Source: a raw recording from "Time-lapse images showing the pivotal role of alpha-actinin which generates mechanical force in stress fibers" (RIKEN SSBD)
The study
The authors express an shRNA against all four isoforms of the actin crosslinker alpha-actinin, or a non-targeting shRNA, in mouse C2C12 myoblasts. They record stress fibers by confocal time-lapse, GFP-actin by FRAP, and sparse cells by phase contrast on fibronectin-coated glass or soft gel.

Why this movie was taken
It is one of several recordings in a single-cell migration assay made to compare knockdown and control cells on the two substrates. Here knockdown cells (not knockouts) were seeded sparsely on a 2.3 kPa fibronectin-coated polyacrylamide gel and grown overnight. Grey is phase contrast (Nikon BioStation IM, 37 C, 5% CO2); there is no fluorescence, so alpha-actinin and stress fibers are not labelled. Single panel, 353 x 265 µm, 0.441 µm per pixel; 25 frames, 10 min apart, 0 to 240 min. No stimulus or drug is recorded. One of 7 focal planes (2 µm apart) is shown throughout. Contrast is fixed, so bright halos can clip; drift and background are uncorrected. A field-wide brightness change is probably instrumental, and stationary blurred rings or shading are probably optical or out-of-focus material (both inferred).

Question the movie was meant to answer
How do the shape and position of alpha-actinin knockdown cells on a soft gel change, if at all, over 4 hours?

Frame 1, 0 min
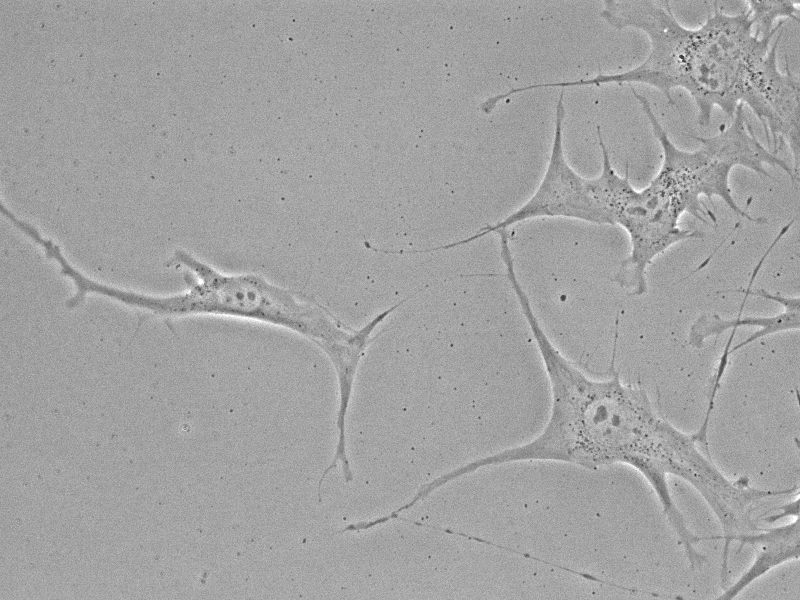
These mouse myoblasts crawl by pushing out actin-rich protrusions, gripping fibronectin through integrin adhesions and pulling the body and rear along with actomyosin. Alpha-actinin normally crosslinks actin filaments, including those in stress fibers, and helps connect them to adhesions. Here all four isoforms are targeted, on a gel far softer than glass that gives way under traction. The recording asks whether such cells can still reshape, release old attachments and move; without the control, no feature can yet be credited to the knockdown.

At the start the cells are attached and well spread after their night on the gel. Each sends several long, tapering arms from a thin body, and the edges between arms curve inward, as expected if the cortex is under tension between a few anchored tips. The isolated cell is strongly elongated, with one arm running out of view and a forked opposite end, so its direction of travel is unclear. Some arms end in small fans, probably active lamellipodia, while fine, beaded strands look like retraction fibers or thinned tails left by earlier movement. Nuclei with distinct nucleoli, surrounded by granules that are probably vesicles or lipid droplets, suggest healthy interphase cells. Several cells on the crowded side touch or overlap, so neighbours may influence their movement.

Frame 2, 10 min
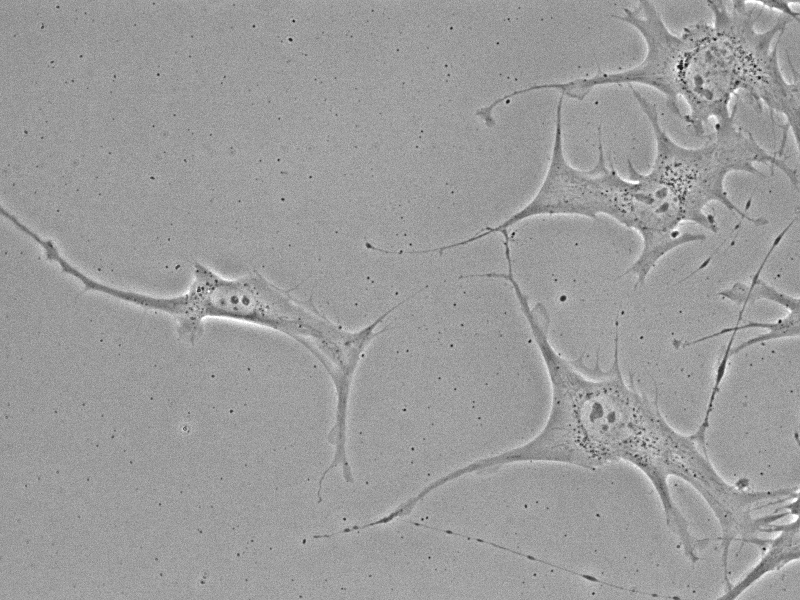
The knockdown cells are remodelling their edges quickly while most long anchors hold. Small fans have appeared along the sides of existing arms, on the uppermost cell and on the arm of the large lower cell, so protrusion, probably driven by branched actin assembly, is not confined to the tips. The isolated cell has swapped a narrow side projection near its nucleus for short lobes on both sides, yet its forked end has barely moved.

Other extensions are being lost or reshaped. The middle cell's blunt lower fan has become pointed, with a curved edge between two prongs, as if the membrane pulled back between surviving adhesions, and its nucleus has shifted by roughly 5 µm toward its upper neighbour. At the field edge, one cell's fan has given way to a slender arm while a sister arm now carries a broader tip. These exchanges show local protrusion and retraction, but not yet sustained migration in any direction.

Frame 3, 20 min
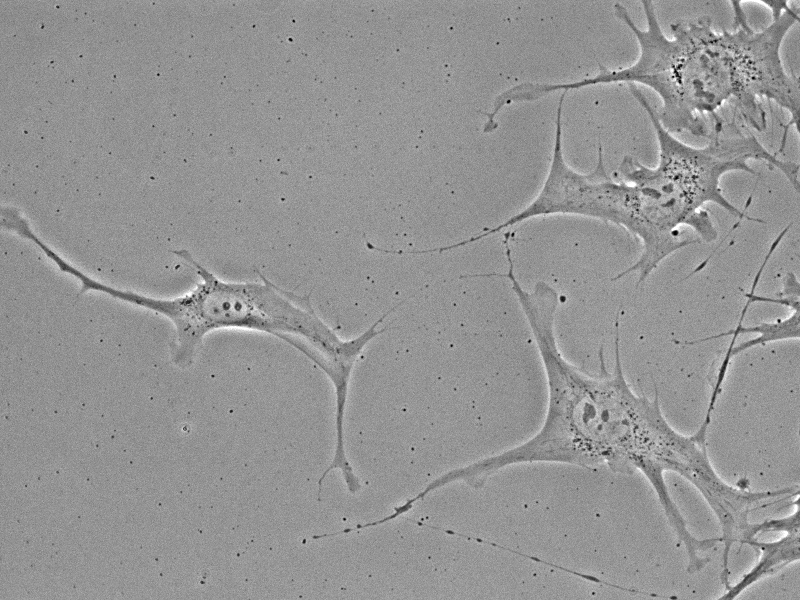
The knockdown cells are still pushing membrane out along arms they already have, and the fans seem to travel outward. On the large lower cell, the small side fan has become a broad lamella whose front lies about 10 µm farther along the arm, while the strand beyond it has thinned and beaded. The uppermost cell's side fan has gone, and a swelling now sits roughly 20 µm nearer the tip. With 10 min between frames this could be one moving protrusion or a replacement, but a travelling wave of actin assembly would fit.

The isolated cell is extending both lobes, the lower by about 10 µm, and its nucleus has shifted about 5 µm away from the fork, whose prongs largely hold. Its long arm now has a blunt, broad end at the field edge, probably a fan. The middle cell has put out a new lobe beside its shortened prong, yet its nucleus moved little, so its earlier shift did not continue at that pace.

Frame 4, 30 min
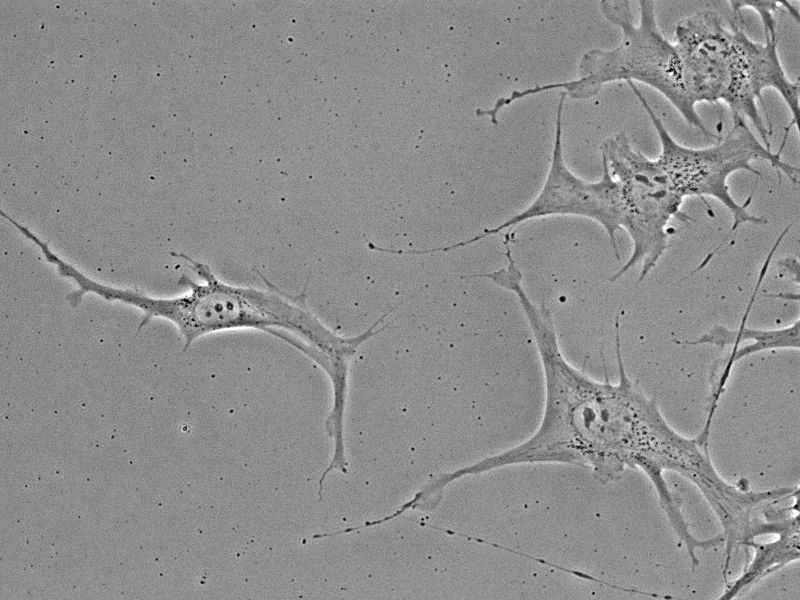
The travelling-fan idea is now better supported. On the large lower cell, the side fan has been replaced by one at the arm's tip, and the small swelling on its left arm by a fan farther out. Both lie roughly 20 µm outward, about 2 µm/min if each is the same protrusion moving, which would fit actin assembly spreading along the arm; the nucleus barely moved. In cultured neurons, growth-cone-like actin waves travel along processes at 2-3 µm/min (PMC5741660), so the speed is plausible.

The uppermost cell shows the biggest change. It has spread a broad lamella at the base of its long arm, while the arm beyond has thinned and beaded. Its ragged edge facing the middle cell has withdrawn into deep arcs between prongs, yet its nucleus moved less than about 4 µm. Adhesions on that side probably released locally, without the body being pulled away.

The middle cell has swapped its recent lobe for a jagged lamella on its opposite side. The isolated cell's lower lobe has collapsed to spikes, but its nucleus has shifted only about 3 µm farther from the fork.

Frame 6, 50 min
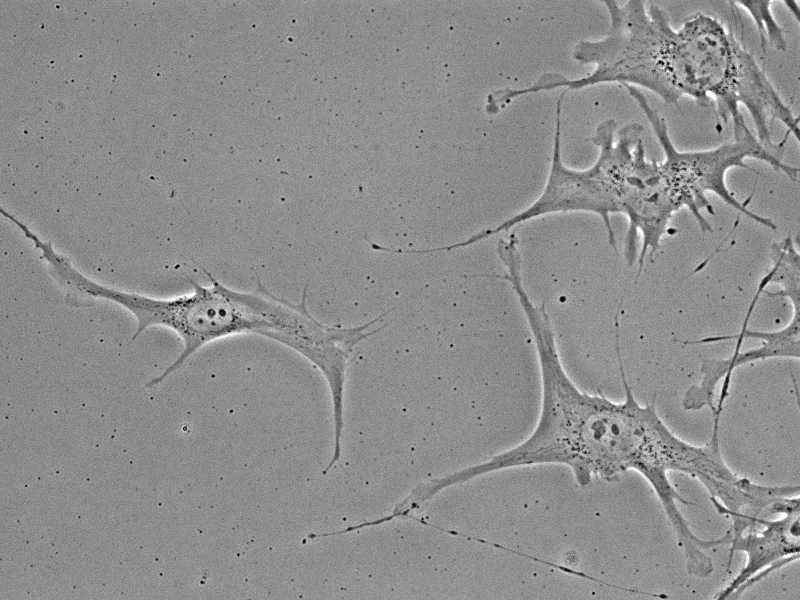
Fans keep appearing along the arms these knockdown cells already have. On the large lower cell, a second side fan appeared at 40 min and had gone by 50 min, when a broad fan filled the formerly thin tip; its left arm showed the same sequence. On the uppermost cell the thinned arm refilled as a ribbon, then narrowed again. Repeated waves of actin assembly would fit. But on both of the large cell's arms the 40 min fan lay nearer the body than the 30 min one, so fans must start anew, and 10 min sampling cannot tell one moving fan from two successive ones.

The large cell's nucleus has moved about 7 µm toward its lower neighbours, where another arm has gained a fan. Its opposite edge drew back while a fine strand stayed anchored, so the body is probably being pulled between old and new attachments.

The isolated cell turned its collapsed lower lobe into an arm roughly 25 µm long, and its lower fork prong shortened by about 10 µm as the fine tip disappeared. Its nucleus has crept only about 3 µm farther from the fork. The middle cell's lower fan has split into narrow prongs without much nuclear movement.

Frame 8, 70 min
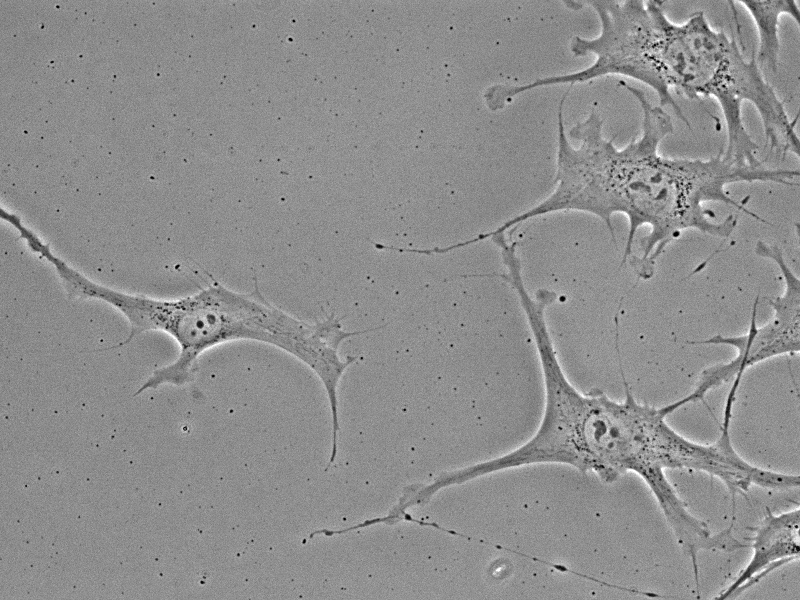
The middle cell has shifted from ruffling to spreading. Its edge toward the uppermost cell rose into thick, phase-bright folds by 60 min, probably ruffles with weak adhesion, then flattened into a lamella by 70 min, while its upward arm broadened. Its nucleus hardly moved, so this is reshaping rather than travel.

The isolated cell's recently formed lower arm widened into a jagged lamella, and its nucleus moved about 6 µm toward that arm over the 20 min. The fork is thinning but still anchored, so traction from the new adhesions is probably pulling the body against a slow-releasing rear.

The field-edge cell's lower arm, led by a fan, extended until its tip touched the large cell by 70 min, making a new cell-cell contact. Fans keep cycling elsewhere. On the large cell's left arm, one again lay about 20 µm farther out after 10 min, and another side fan arose on its upper arm. The uppermost cell lost and rebuilt its tip fan. The large cell's nucleus held where its last advance had left it.

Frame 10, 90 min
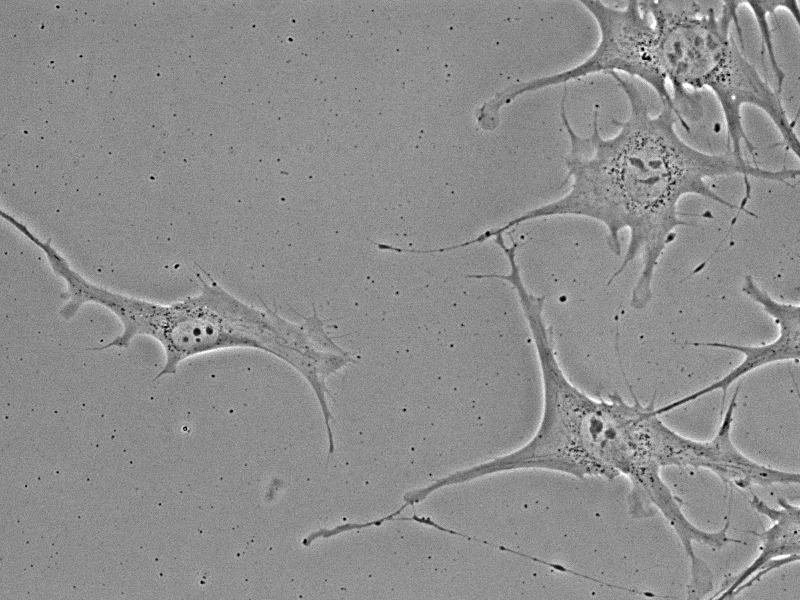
The isolated cell has abandoned its lower arm: the jagged lamella collapsed to a short spike by 80 min, although its nucleus still crept about 5 µm toward that side. Small lobes have sprouted along its long arm and the fork's longest fine upper prongs have withdrawn, so most new adhesions probably don't mature enough to hold.

The middle cell's nucleus has moved about 8 µm toward the uppermost cell, mostly by 80 min, with its granules now ringing the nucleus. Yet its leading lamella shrank to prongs, while a fan-tipped arm grew roughly 12 µm the opposite way, suggesting competing pulls rather than one established front.

On the large cell, a swelling reached the left arm's branch point and the beaded strand beyond refilled, as expected if waves carry material outward. A strand on its far side shortened by roughly 30 µm within 10 min, as if a tensed anchor let go, but its nucleus held still. The field-edge cell's lower arm, meanwhile, thinned into a straight cable and by 90 min overlapped the large cell's body almost to its nucleus.

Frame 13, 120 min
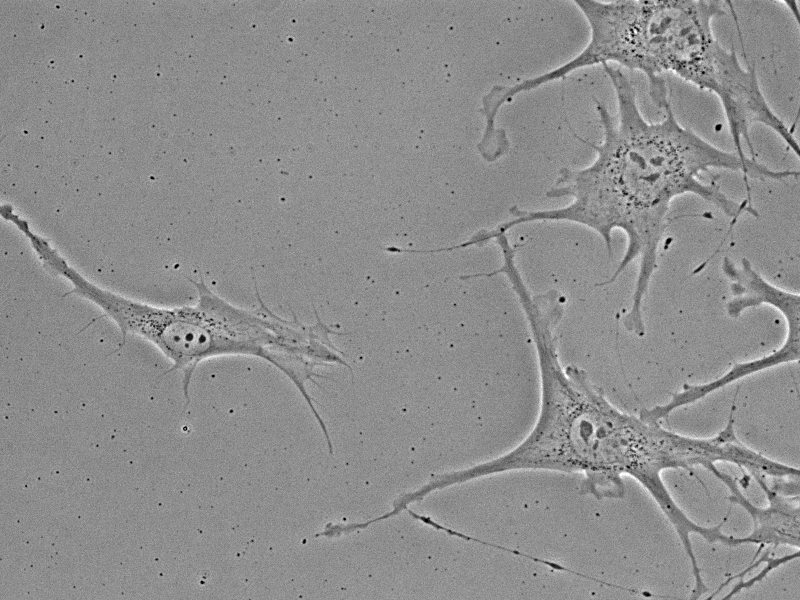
The knockdown cells are now redistributing protrusion between arms, most clearly in the cell at the field edge. Its slender middle arm withdrew by 110 min, leaving a smooth concave edge. By 120 min the arm above had burst into several lobes and the one below, still touching the large cell, had thickened, with a ragged tip. Freed membrane and actin may feed the survivors, though the timing alone can't prove it.

The uppermost cell's tip fan has grown steadily, about 14 µm in 30 min, bending away from the arm's axis. Its nucleus moved roughly 9 µm away from the middle cell, mostly after 110 min, as the ruffled edge between them smoothed.

The large cell's nucleus shifted about 4 µm toward its left arm, where a swelling passed the branch but the tip still shortened slightly. The isolated cell briefly made a lower fan at 110 min, then lost it. Its nucleus crept about 4 µm farther from the fork, which is splitting into strands while its long lower prong stays anchored.

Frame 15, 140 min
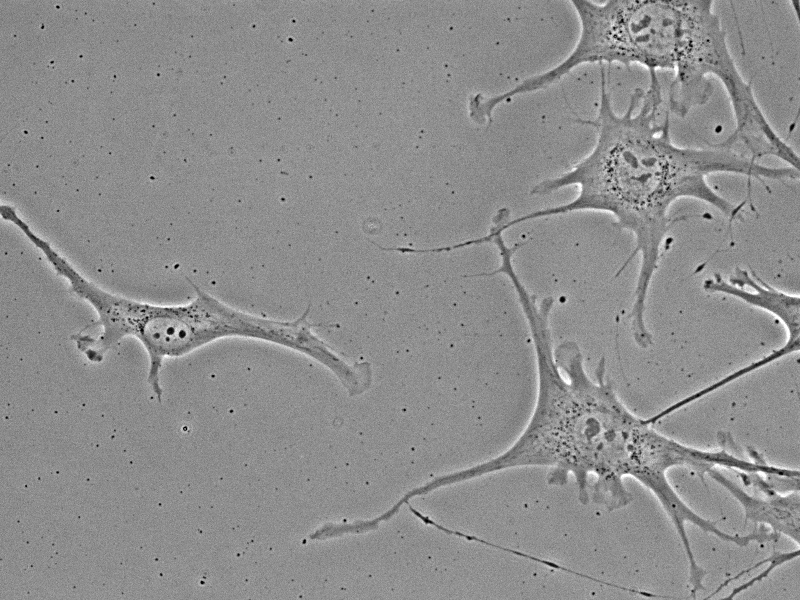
The isolated cell has finally released part of its trailing attachment. The fork's long lower prong held through 130 min but was gone by 140, leaving one smoother, tapered arm. Its nucleus moved about 9 µm farther from the fork, mostly in those last 10 minutes, as expected if the prong had been resisting contraction. Yet a fan formed at the fork's tip by 130 min and then broadened, so calling that end the rear was too simple; it can still protrude. A ruffled lobe also emerged at the base of the long arm.

The uppermost cell lost its steadily growing fan: its tip shrivelled by 130 min and the arm then shortened by about 20 µm, while a new lamella spread toward the middle cell. The field-edge cell's lobes likewise collapsed to spikes, and its lower arm became thin and straight, probably under tension.

The large cell put out broad ruffled lobes at the base of its upward arm and along its opposite edge, so protrusion here arises from the body as well as the arms. The tip of its left arm refilled after the swelling passed the branch, again fitting outward waves, and its nucleus drifted back about 3 µm.

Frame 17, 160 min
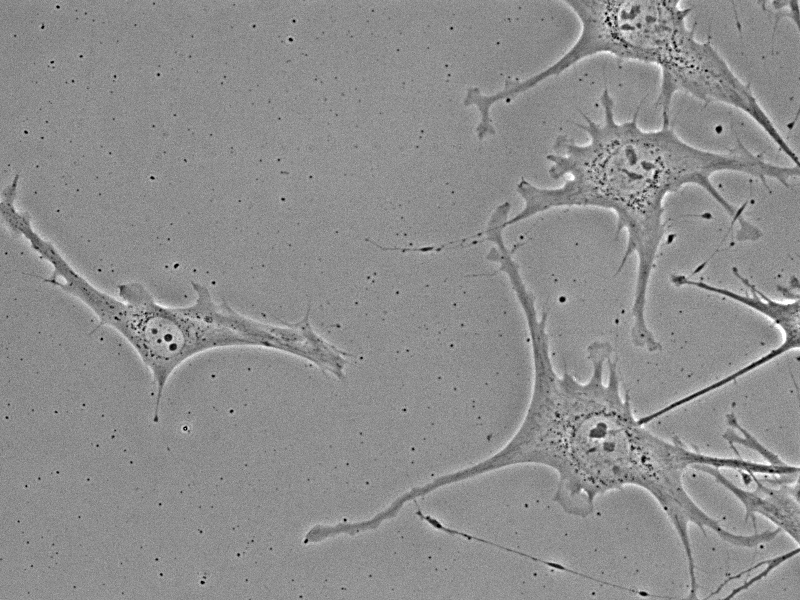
The isolated cell keeps detaching at its fork without travelling. Its forked tip stretched about 10 µm further by 150 min, then pulled back roughly 20 µm to a ragged end by 160. Yet its nucleus moved only about 2 µm and became rounder, so loosening the fork does not by itself carry the body forward. The ruffled lobe at the long arm's base collapsed, a fan appeared and vanished farther out, and new lobes rose on the upper flank, so protrusion still has no stable front.

The uppermost cell's lamella toward the middle cell withdrew after 150 min, leaving a narrow prong, probably still adhering, while its nucleus shifted about 5 µm away. The middle cell broadened its left arm, but its nucleus mainly rotated, moving only 2-3 µm.

On the large cell, several lower ruffles gave way to one broad lobe, but its nucleus barely moved. The long beaded strand below it now hangs from the left arm's branch by only a fine thread. The field-edge cell's upper arm lengthened by roughly 15 µm, mostly by 150 min, while its lower arm held.

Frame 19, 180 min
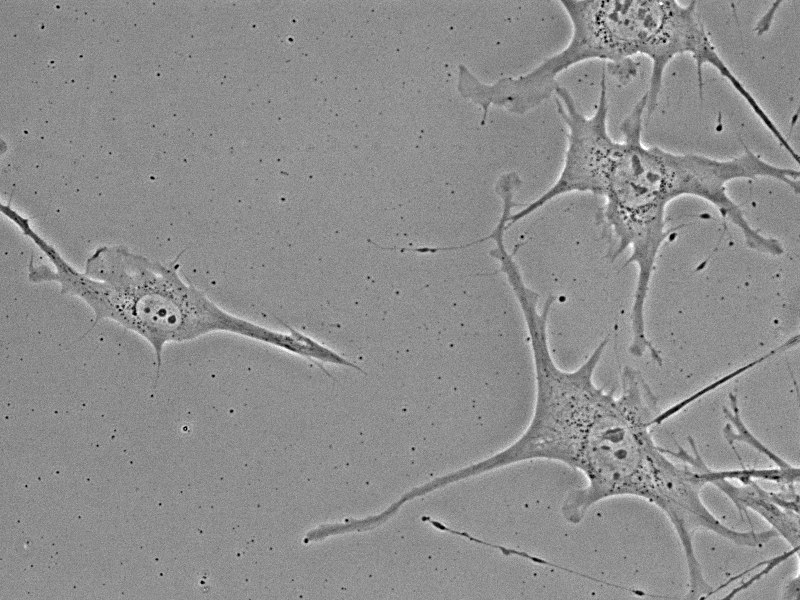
The field-edge cell has lost a major attachment. Its upper arm lengthened and thinned by 170 min until its tip reached the middle cell's lower arm. By 180 min that arm and the cell body had left the field, a withdrawal of at least 60 µm, while the lower arm stayed anchored beside the large cell. Such an abrupt change probably reflects adhesion failure and elastic, actomyosin-driven recoil toward attachments out of view.

The isolated cell now shows a better match between protrusion and movement. Its upper-flank lobes merged into a broad lamella by 170 min, and its nucleus then moved about 10 µm toward it by 180 min. The lower spike shortened and the ragged fork narrowed to a pointed tail, consistent with traction at the lamella, though it may not last.

The uppermost cell rebuilt its arm tip as a wide lamella while its opposite side narrowed into a taut strand. The middle cell's left arm thinned as its nucleus shifted about 6 µm toward its lower arm, and the large cell's upward arm grew past it. The large cell's nucleus moved roughly 6 µm away from its steady left arm. The beaded strand below lost its visible thread to that arm and ended in a blunt knob, as if it had come free.

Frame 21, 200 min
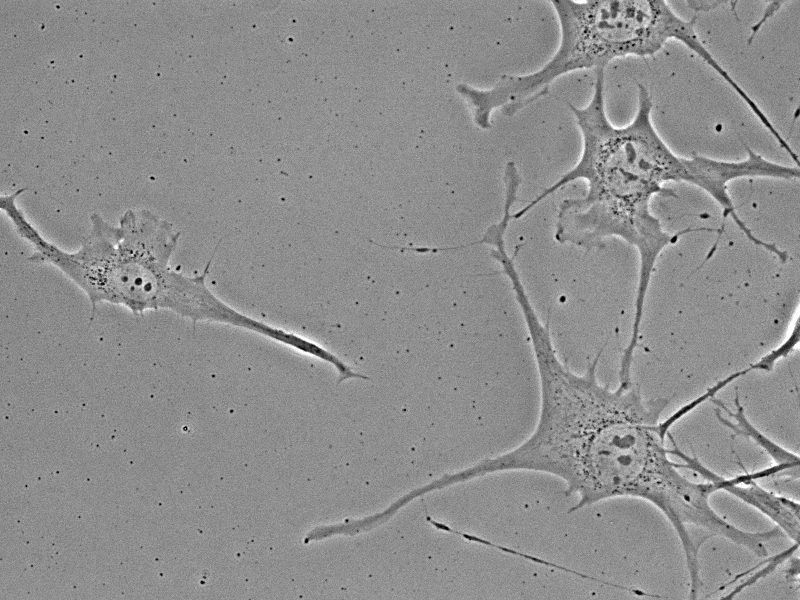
The isolated cell is now migrating in a more sustained way. Its nucleus moved about 11 µm toward the upper-flank lamella and long arm by 190 min, then about 5 µm more, as the lamella frayed into lobes and rebuilt broader. The lower spike was lost, but the dense tail stayed anchored and the cell stretched. Traction at this front probably outweighs the rear's grip without yet releasing it.

The middle cell built a ruffle near its lower arm into a broad lamella. That arm first gained a tip fan, then lengthened to meet the large cell, while its lower-right arm thinned and beaded. Its nucleus still moved about 6 µm the opposite way, so nuclear position doesn't simply follow the newest protrusion.

The uppermost cell withdrew its prongs facing the middle cell, and its nucleus moved about 5 µm toward its arm, whose thinned shaft refilled. The large cell's lower lobe collapsed to a spike with little nuclear movement. The field-edge cell's surviving lower arm thickened, probably as cytoplasm re-entered it after the recoil.

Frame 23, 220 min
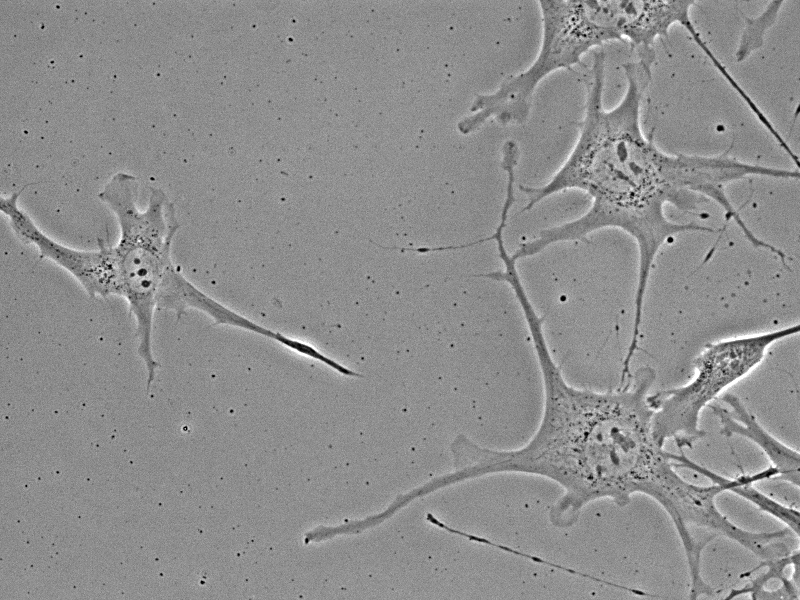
The field-edge cell has reversed course, with its body pulled back into view along the lower arm it kept. A ruffled lamella and granular cytoplasm filled that arm by 210 min. By 220 the body had advanced roughly 20 µm more, rounding up beside the large cell and leaving a taut arm behind it. The earlier recoil was therefore not a lasting departure; the surviving anchor probably served as a traction point.

The isolated cell's sustained migration now looks less secure. Its upper lamella lengthened by about 15 µm and its nucleus followed by about 6 µm, turning upright, but a new lower arm grew the opposite way and the tail still holds. Opposing adhesions are probably narrowing the body.

The middle cell drew its jagged lamella out into an arm touching the large cell's upward arm, with little nuclear movement. The uppermost cell's tip shrivelled, then refilled within 10 minutes, and the large cell raised another side fan on its left arm, continuing the protrusion cycles.

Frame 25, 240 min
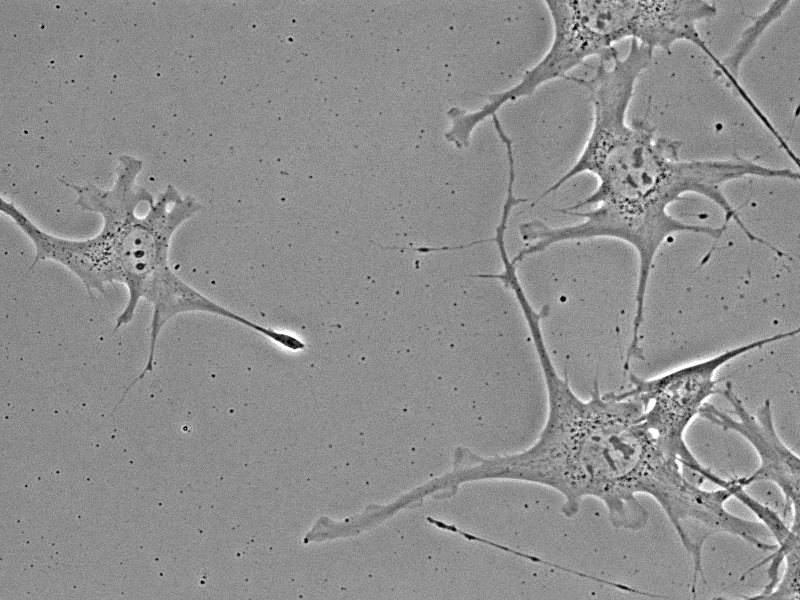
The isolated cell is finally releasing its rear. Its dense tail pulled in by roughly 8 µm by 230 min and about 16 µm more by 240, ending as a thick bulb, probably because adhesions failed under actomyosin tension. Its nucleus advanced only about 7 µm toward the upper lamella, so most of the release went into shortening the tail. The opposing lower arm thinned to a fine strand, weakening my doubt that it would stall the movement, although the front is now split into lobes.

The field-edge cell's body moved about 24 µm farther, mostly by 230 min, then flattened against the large cell while its rear arm stayed taut. The large cell's upward arm extended to meet the uppermost cell, yet its nucleus barely moved.

Over 4 hours these knockdown cells could protrude, detach and move on soft gel, but unequally: the isolated and uppermost cells each ended about 50 µm from where they began, the large and middle cells under 20 µm. Attributing that to alpha-actinin loss needs the control.

